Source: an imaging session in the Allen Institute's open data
# Somatostatin cells that agree about pictures and disagree about change

Show a mouse eight photographs it has known for weeks, and the somatostatin (Sst) interneurons of its visual cortex might be expected to supply much the same inhibition for each. In this mouse they did not. Five photographs drove them strongly and three drove them little, and cells in two visual areas agreed on which were which. A small turn of the eye could then change a cell's preference among the strong five.

The cells parted company when the picture changed or went away. Some answered a change with well above their usual response, others with about half. On the blank screen after the task every shallower cell fell silent, even while the mouse ran, whereas most cells less than 100 µm deeper carried on. One cell did the opposite of all the rest and was most active between pictures. These observations come from 17 cells in one animal, so they show what Sst cells can do more securely than how often they do it.

## The circuit and the experiment

Other work has established the outline of the circuit. Most Sst cells in the upper cortex inhibit the dendrites of pyramidal neurons. They pool excitation from many of those neurons, through synapses that strengthen during sustained firing, and they help large stimuli suppress the cortical response (Adesnik et al., 2012, Nature). They inhibit, and are inhibited by, a second class of interneuron, the VIP cells. The two classes prefer opposite conditions, with Sst cells favouring high contrast and VIP cells low (Millman et al., 2020, eLife).

Here the Sst cells of a six-month-old male mouse expressed the calcium indicator GCaMP6f and were imaged about 11 times a second. Eleven lay in primary visual cortex (V1), at depths of 225 and 300 µm. Six lay in the neighbouring lateromedial area (LM), at 213 and 300 µm. The shallower cells belong to layer 2/3, and the deeper ones probably sit near its border with layer 4.

For an hour a photograph flashed for 250 ms every 750 ms, and the mouse could earn water by licking when it changed. Five minutes of grey screen came before and after, and a 30-second film, shown ten times, closed the session. The mouse had seen these photographs in 41 earlier sessions. This was, however, the first day on which flashes were occasionally left out, 179 times in all.

The mouse worked for only 17 minutes, catching 33 of 62 changes. It then caught none of the remaining 245, although it went on alternating between rest and fast running. That makes it possible to separate movement from work. Below, a response means the rise in a cell's fluorescence after a flash, as a percentage of its resting brightness.

## Two areas favour the same pictures

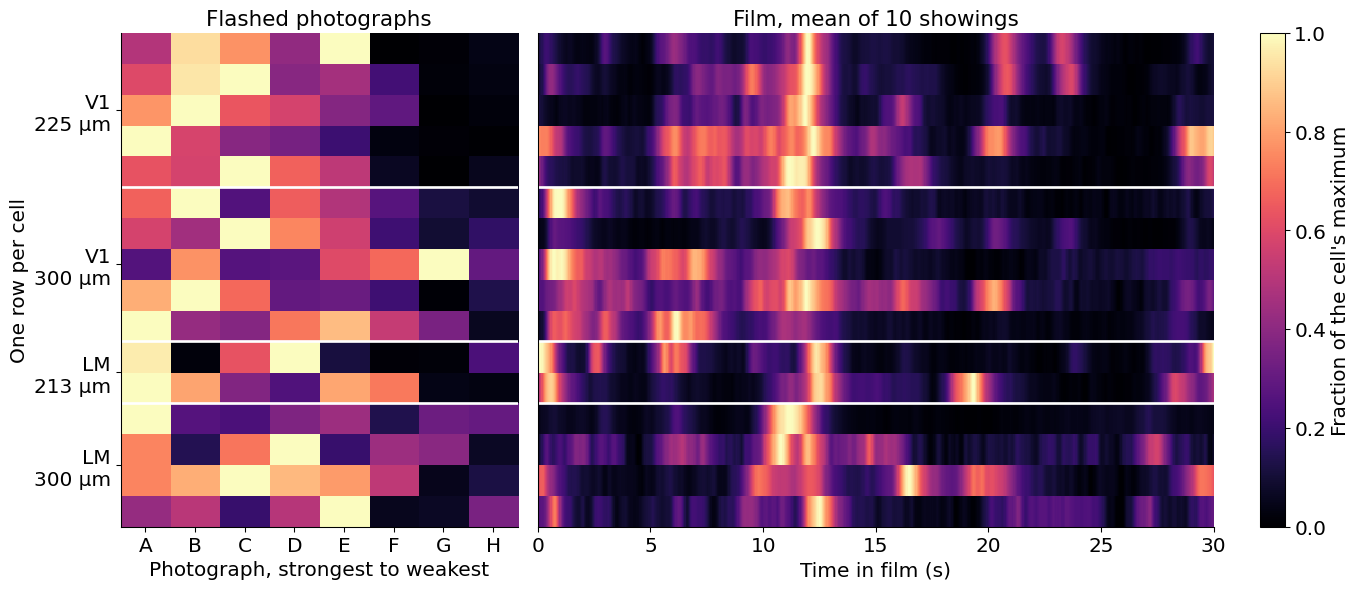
Sixteen of the 17 cells responded to the flashes, with a median rise of 54% for their best photograph. Five photographs, A to E in the figure, evoked on average 55–73% of each cell's best response. The other three evoked 13–27%. Fifteen of the 16 cells had their favourite among the strong five, and in shallow V1 the two weakest photographs evoked almost nothing. The division held during work, idle running and rest.

The preferences of any two cells correlated by 0.40 on average, where shuffled preferences rarely exceeded 0.07. Agreement between V1 and LM (0.38) was nearly as good as within an area (0.43). Yet nearly all of it lay in the division between strong and weak. Among the five strong photographs the correlation was −0.01, so each cell ranked these in its own way. The cells were individual enough that a single flash's responses identified the photograph 63% of the time on held-out trials, against 12.5% by chance.

The film brought out the same agreement. About 12 seconds in, 14 of the 16 cells were above half their maximum at once. Randomly shifting the cells' time courses typically gave six, and never more than 12. Ten cells reached their highest point of the whole film within the same 2.5 seconds. Film peaks were a median 2.9 times those for the best photograph, though part of that will be calcium accumulating under continuous stimulation.

A likely explanation is that each Sst cell sums the activity of nearby pyramidal neurons, and that some scenes excite this part of the visual map much more than others. Local contrast is the obvious candidate, but the pictures were not available to check. Whatever the feature, long familiarity had not evened it out. Dendrites in both areas presumably received very different amounts of Sst inhibition depending on the photograph.

## A blank screen separates shallow from deep

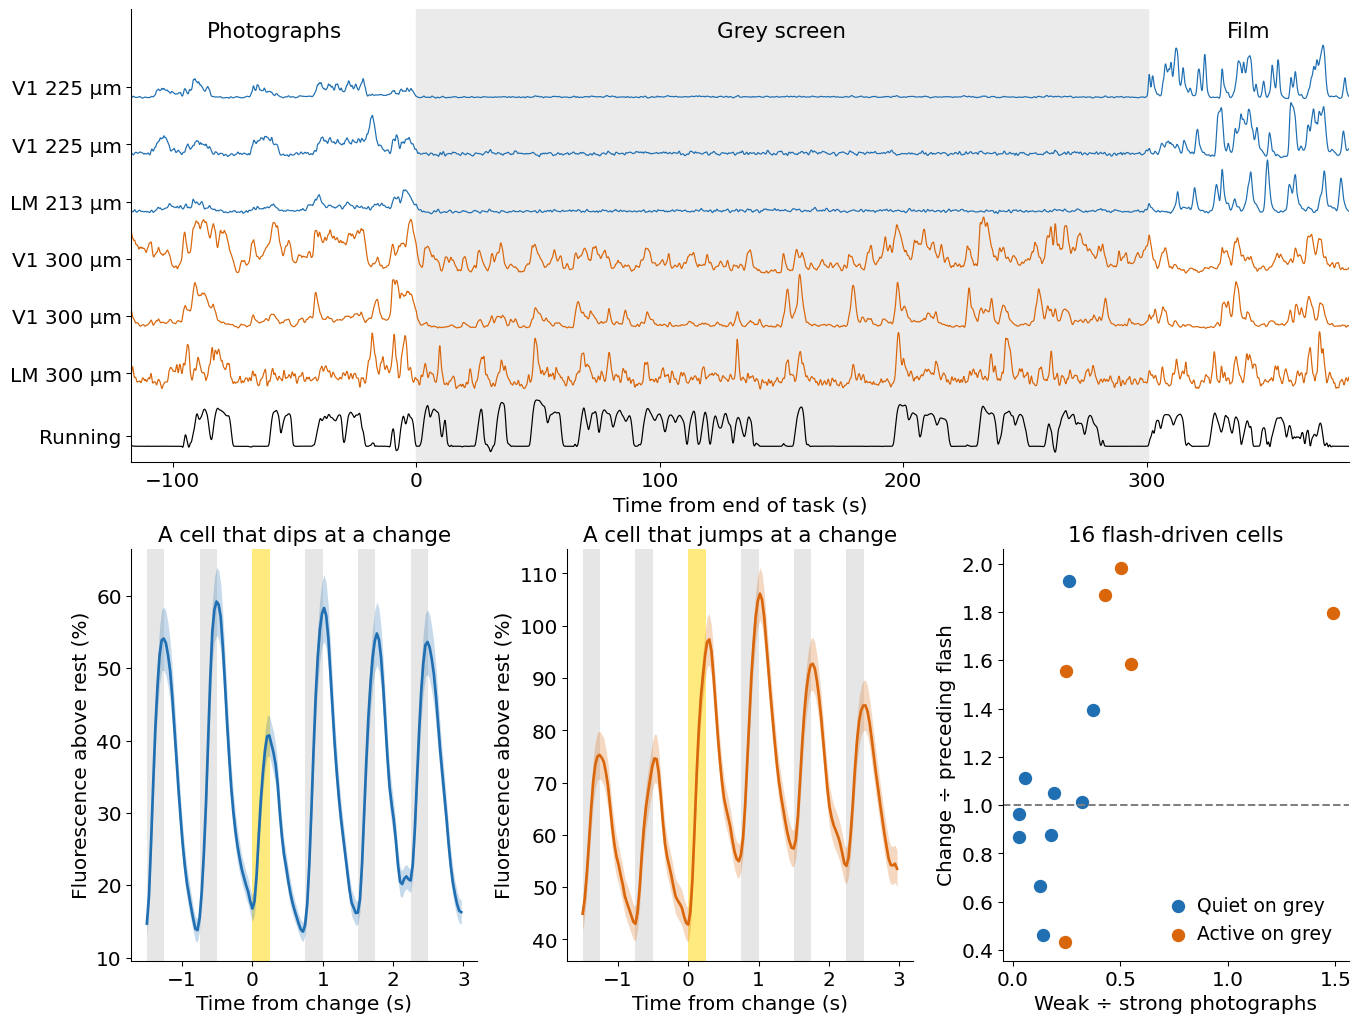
When the task ended and the screen turned grey, ten cells stopped (top panel, blue). Each produced at most two detectable calcium events in five minutes, although the mouse ran for more than half of that time. They came back when the film began, so they had not faded or slipped out of view. The other seven cells produced 8–63 events each (examples in orange).

All seven active cells lay at 300 µm, five in V1 and two in LM. None of the seven shallower cells was among them. Three of the active cells clearly followed running speed, with correlations of 0.40–0.54. The six that also responded to flashes were less particular about photographs. Their response to the weak three was a median 47% of that to the strong five, compared with 16% in the quiet cells.

In other work, running excites Sst cells during visual stimulation but has little effect in darkness (Pakan et al., 2016, eLife). On a grey screen it excites most of them (Dipoppa et al., 2018, Neuron), so the quiet cells are the more surprising group. The deep cells may simply rest closer to threshold, where ongoing cortical activity, arousal or weak visual input makes them fire. They might also be a different subtype, since molecular subtypes of interneuron differ in their dependence on brain state (Bugeon et al., 2022, Nature).

The division was not fixed. On the grey screen before the task, one shallow V1 cell was plainly active and two of the deep cells barely were. Depth seems to bias a cell's behaviour without dictating it.

## A change boosts some cells and checks others

The lower panels of the same figure show what happened when one familiar photograph replaced another. Across 277 changes, seven cells responded 1.4–2.0 times as strongly as they had to the flash before, or 1.2–1.7 times allowing for calcium still decaying from earlier flashes. Six of these lay at 300 µm. Three cells, all in V1, responded only 0.43–0.66 times as strongly (0.52–0.74 with that allowance). The remaining six showed no clear difference.

The dip lasted for one flash. On the second showing of the new photograph, those three cells responded 1.9–4.2 times as strongly as on the first. By then the population was largely in agreement again, with 13 of 16 cells reliably above their level before the change and a median ratio of 1.5. Sst activity as a whole therefore peaked about a second after the change. The mouse, when it responded, had typically licked at 0.46 seconds.

Licking and reward did not produce either pattern, because both persisted after the mouse gave up. Nor did light from the surrounding tissue, since both appeared whether or not it was subtracted.

Cells that responded more to weak photographs tended to gain more from a change (rank correlation 0.71). Five of the six flash-driven cells that were active on grey were boosted, against two of the ten quiet cells. But the deepest dip of all belonged to a cell active on grey, and the difference between the groups was not statistically secure. A continuum describes these cells better than two types.

The boost is what a cell would inherit from excitatory inputs that adapt to repetition. The dip needs something more. The same three cells also responded at only 0.46–0.70 of normal after an omitted flash, when the photograph had not changed, although one LM cell without a dip fell as far. The three seem to need the same picture to have appeared a moment earlier. Slowly facilitating input could do this, as could a brief burst of inhibition, perhaps from VIP cells, whenever the sequence breaks. Sst cells with opposite forms of adaptation have been reported in V1 before (Heintz et al., 2022, Nature Communications). One guess at the consequence is that some pyramidal dendrites are briefly released from inhibition just as new information arrives, while others are held more tightly.

## Running matters more than working

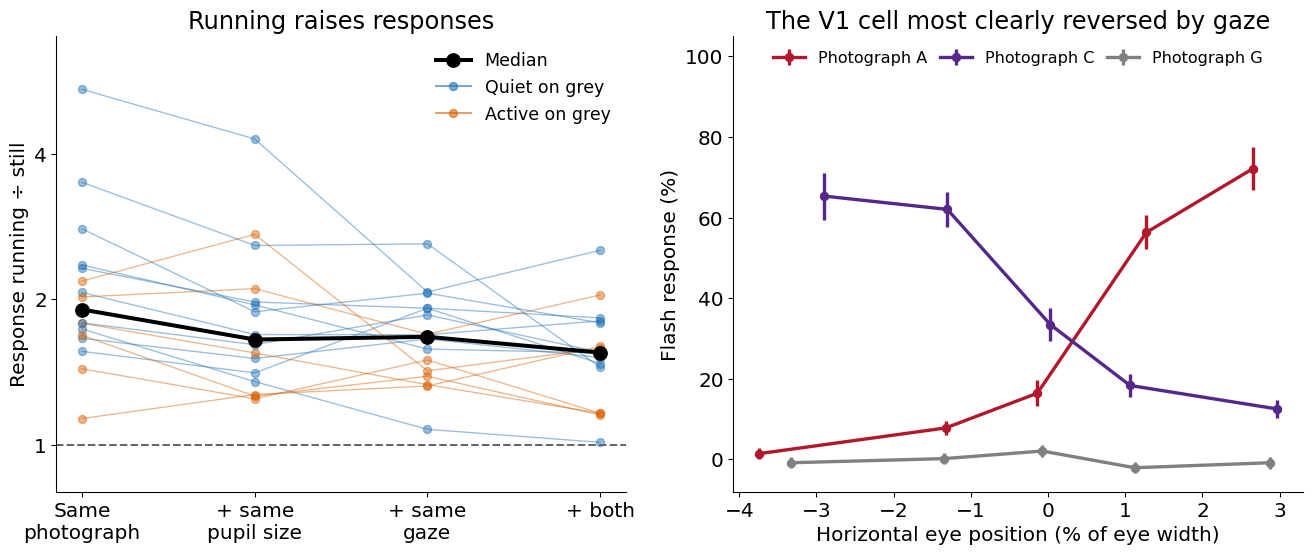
After the mouse had stopped working, all 16 flash-driven cells responded more to the same photograph during running than during rest (left panel). The median factor was 1.9, with a range of 1.1–5.4. It was nearly the same within a single series of repeats, with running and rest only seconds apart, which rules out slow drift. The cells also told the photographs apart better, identifying 76% of flashes during running and 49% at rest.

Work added nothing that could be detected. Responses while the mouse ran and worked were a median 0.90 of those while it ran and ignored the task. That comparison sets the early session against the late, so a modest effect could be hidden.

Running did not come alone, however. The pupil widened and the eye moved to a different position. Matching either pupil size or gaze reduced the running factor to about 1.7. Matching both left 1.55 (plausibly 1.3–1.8). Part of the doubling thus goes with arousal and with where the mouse was looking.

During the flashes, these cells contradicted the simple idea that running switches Sst cells off through VIP cells. Running boosted cells that it could not rouse on the later grey screen, which suggests that they mainly inherit the gain from the visually driven neurons that excite them. Without pictures there was one clear exception. The shallow V1 cell that was active before the task produced all 22 of its events when the mouse had slowed or stopped (correlation with speed −0.44), as release from VIP inhibition would predict.

## A turn of the eye changes a cell's favourite

Gaze had a large effect in its own right. The right panel shows the most striking case, a shallow V1 cell, while the mouse was moving. Between the two outer thirds of the range of eye positions, its response to photograph A grew from 2% to 64%, while its response to photograph C fell from 66% to 13%. Those positions differed by only about 5% of the width of the eye, and running speed and pupil size were nearly the same in both.

No other cell reversed so completely, but the favourite photograph differed between the two positions in 10 of 16 cells. Random divisions of the trials typically changed it in five. Across the session, the photograph alone predicted a median 20% of a cell's flash-to-flash variation on held-out trials. Behavioural state and slow trends raised this to 27%, and gaze raised it to 33%.

The effect followed the eye promptly. Across 65 abrupt gaze shifts in the middle of a series of repeats, responses stepped up or down as predicted from other trials. The correlation was 0.57, compared with 0.12 when shifts in the same direction were swapped with each other. A general change in arousal would not readily raise one photograph's response and lower another's in the same cell.

The simplest account is that the eye slides different parts of the picture across each cell's receptive field. Although Sst cells pool many inputs, these ones remained sensitive to exactly what fell where. The weak photographs stayed weak at both eye positions, so the shared preference survived while individual rankings moved.

## Shared fluctuations, individual timing

Cells also rose and fell together from one flash of a photograph to the next, with a mean pairwise correlation of 0.17. Running, pupil size, gaze, brain motion and slow trends accounted for nearly half of this, leaving 0.09, where time-shifted traces gave less than 0.01. What remained was strongest within V1 (0.15) and weaker within LM (0.05) and between the areas (0.06). Pairs with similar preferences fluctuated together more, as expected if they draw on overlapping sets of excitatory neurons.

On the grey screen, the six deep cells that were both flash-driven and active correlated by 0.33. Pairs split between V1 and LM correlated by 0.31, mostly through one LM cell. Allowing for running and pupil size lowered the overall figure only to 0.27, so they probably share an input that these outward signs of arousal do not fully capture. Their events clustered just after the eye jumped, often as a run began.

Averaged over flashes, cells joined the response in a repeatable order. They reached half their peak 75–175 ms after a strong photograph appeared, and those times correlated by 0.94 between separate halves of the trials. The order did not follow the visual hierarchy. The median was 110 ms in V1 and 100 ms in LM, and the two fastest cells were in LM. Timing also depended on the picture: one V1 cell took about 105 ms for one photograph and 240 ms for another. Calcium handling may contribute to differences between cells, but it explains that difference within a cell poorly. The excitation reaching the cell probably builds at different rates for different scenes.

## One cell fills the gaps

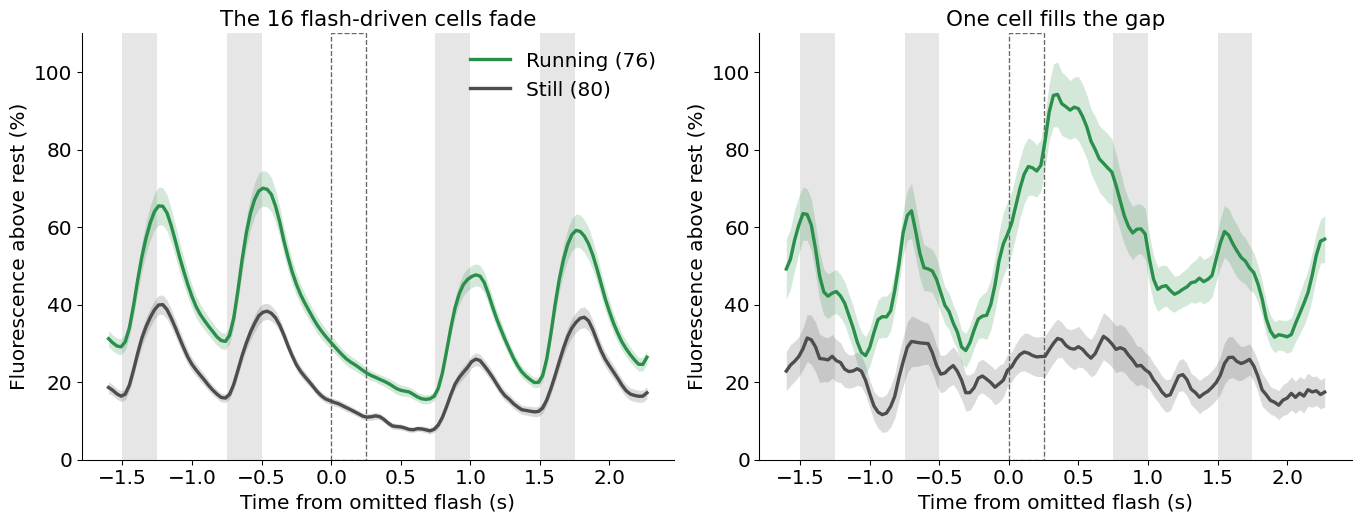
When a flash was omitted, the 16 flash-driven cells gave no response at the expected moment, even to the first 20 omissions the mouse had ever met. Their fluorescence went on decaying, and only one deep cell turned upward, late in the gap. The mouse was sensitive to the interruption. While working, it licked during none of 32 omissions, but it licked at 14 of 34 returning flashes (41%), compared with 13% of ordinary repeats.

The seventeenth cell, a dim one in deep V1, ran in opposite phase. It began to brighten about 280 ms before each flash and turned down about 60 ms after the picture appeared. When no picture came, it climbed until about 350 ms after the flash was due, then sagged. Its fluorescence rose 45 percentage points above that of an ordinary cycle during running, but only 7 at rest. This was present within the first 20 omissions, and it was visible in the cell's raw signal while the surrounding tissue stayed flat. The film, which drove the other cells so well, evoked no repeatable response and roughly halved its signal relative to grey during running.

This resembles VIP cells in the same task with familiar images (Garrett et al., 2020, eLife). It need not signal a failed prediction. A cell that is excited by running and inhibited by each picture would ramp in every gap, and would do so on the first day. Recordings of spiking in visual cortex likewise show ramps that simply continue through an omission (Nitzan and Buzsáki, 2025, Science Advances). Yet during running this cell was about a third less active on the long grey screen than amid flashes, so pictures probably also leave a rebound or delayed excitation.

The other Sst cells are a possible source of the inhibition, and this cell was most active between flashes of a photograph that most of them ignored. Against that, it was least active with another weak photograph, and its fluctuations were not opposite to theirs. Its identity is also uncertain, because this mouse line labels a small share of other interneurons, though those reported are fast-spiking rather than VIP cells (Hu et al., 2013, Frontiers in Neural Circuits).

## What this adds up to

In this mouse, Sst activity depended chiefly on what fell on the retina and on whether the animal was moving, and showed no gain when it was earning water. Most shallow cells behaved like feedback inhibition that is recruited only when a scene drives the local circuit. Many deeper cells added activity that continued without a picture and rose when the picture changed.

The recording contains no identified pyramidal or VIP cells, so the proposed inputs and consequences remain inferences. The depth comparison rests on one imaging plane per depth in each area, and the V1 cells' resting brightness changed by up to about twofold over the hour, probably as the focus drifted. Whether the shallow and deep styles belong to distinct cell types is a question for more animals.

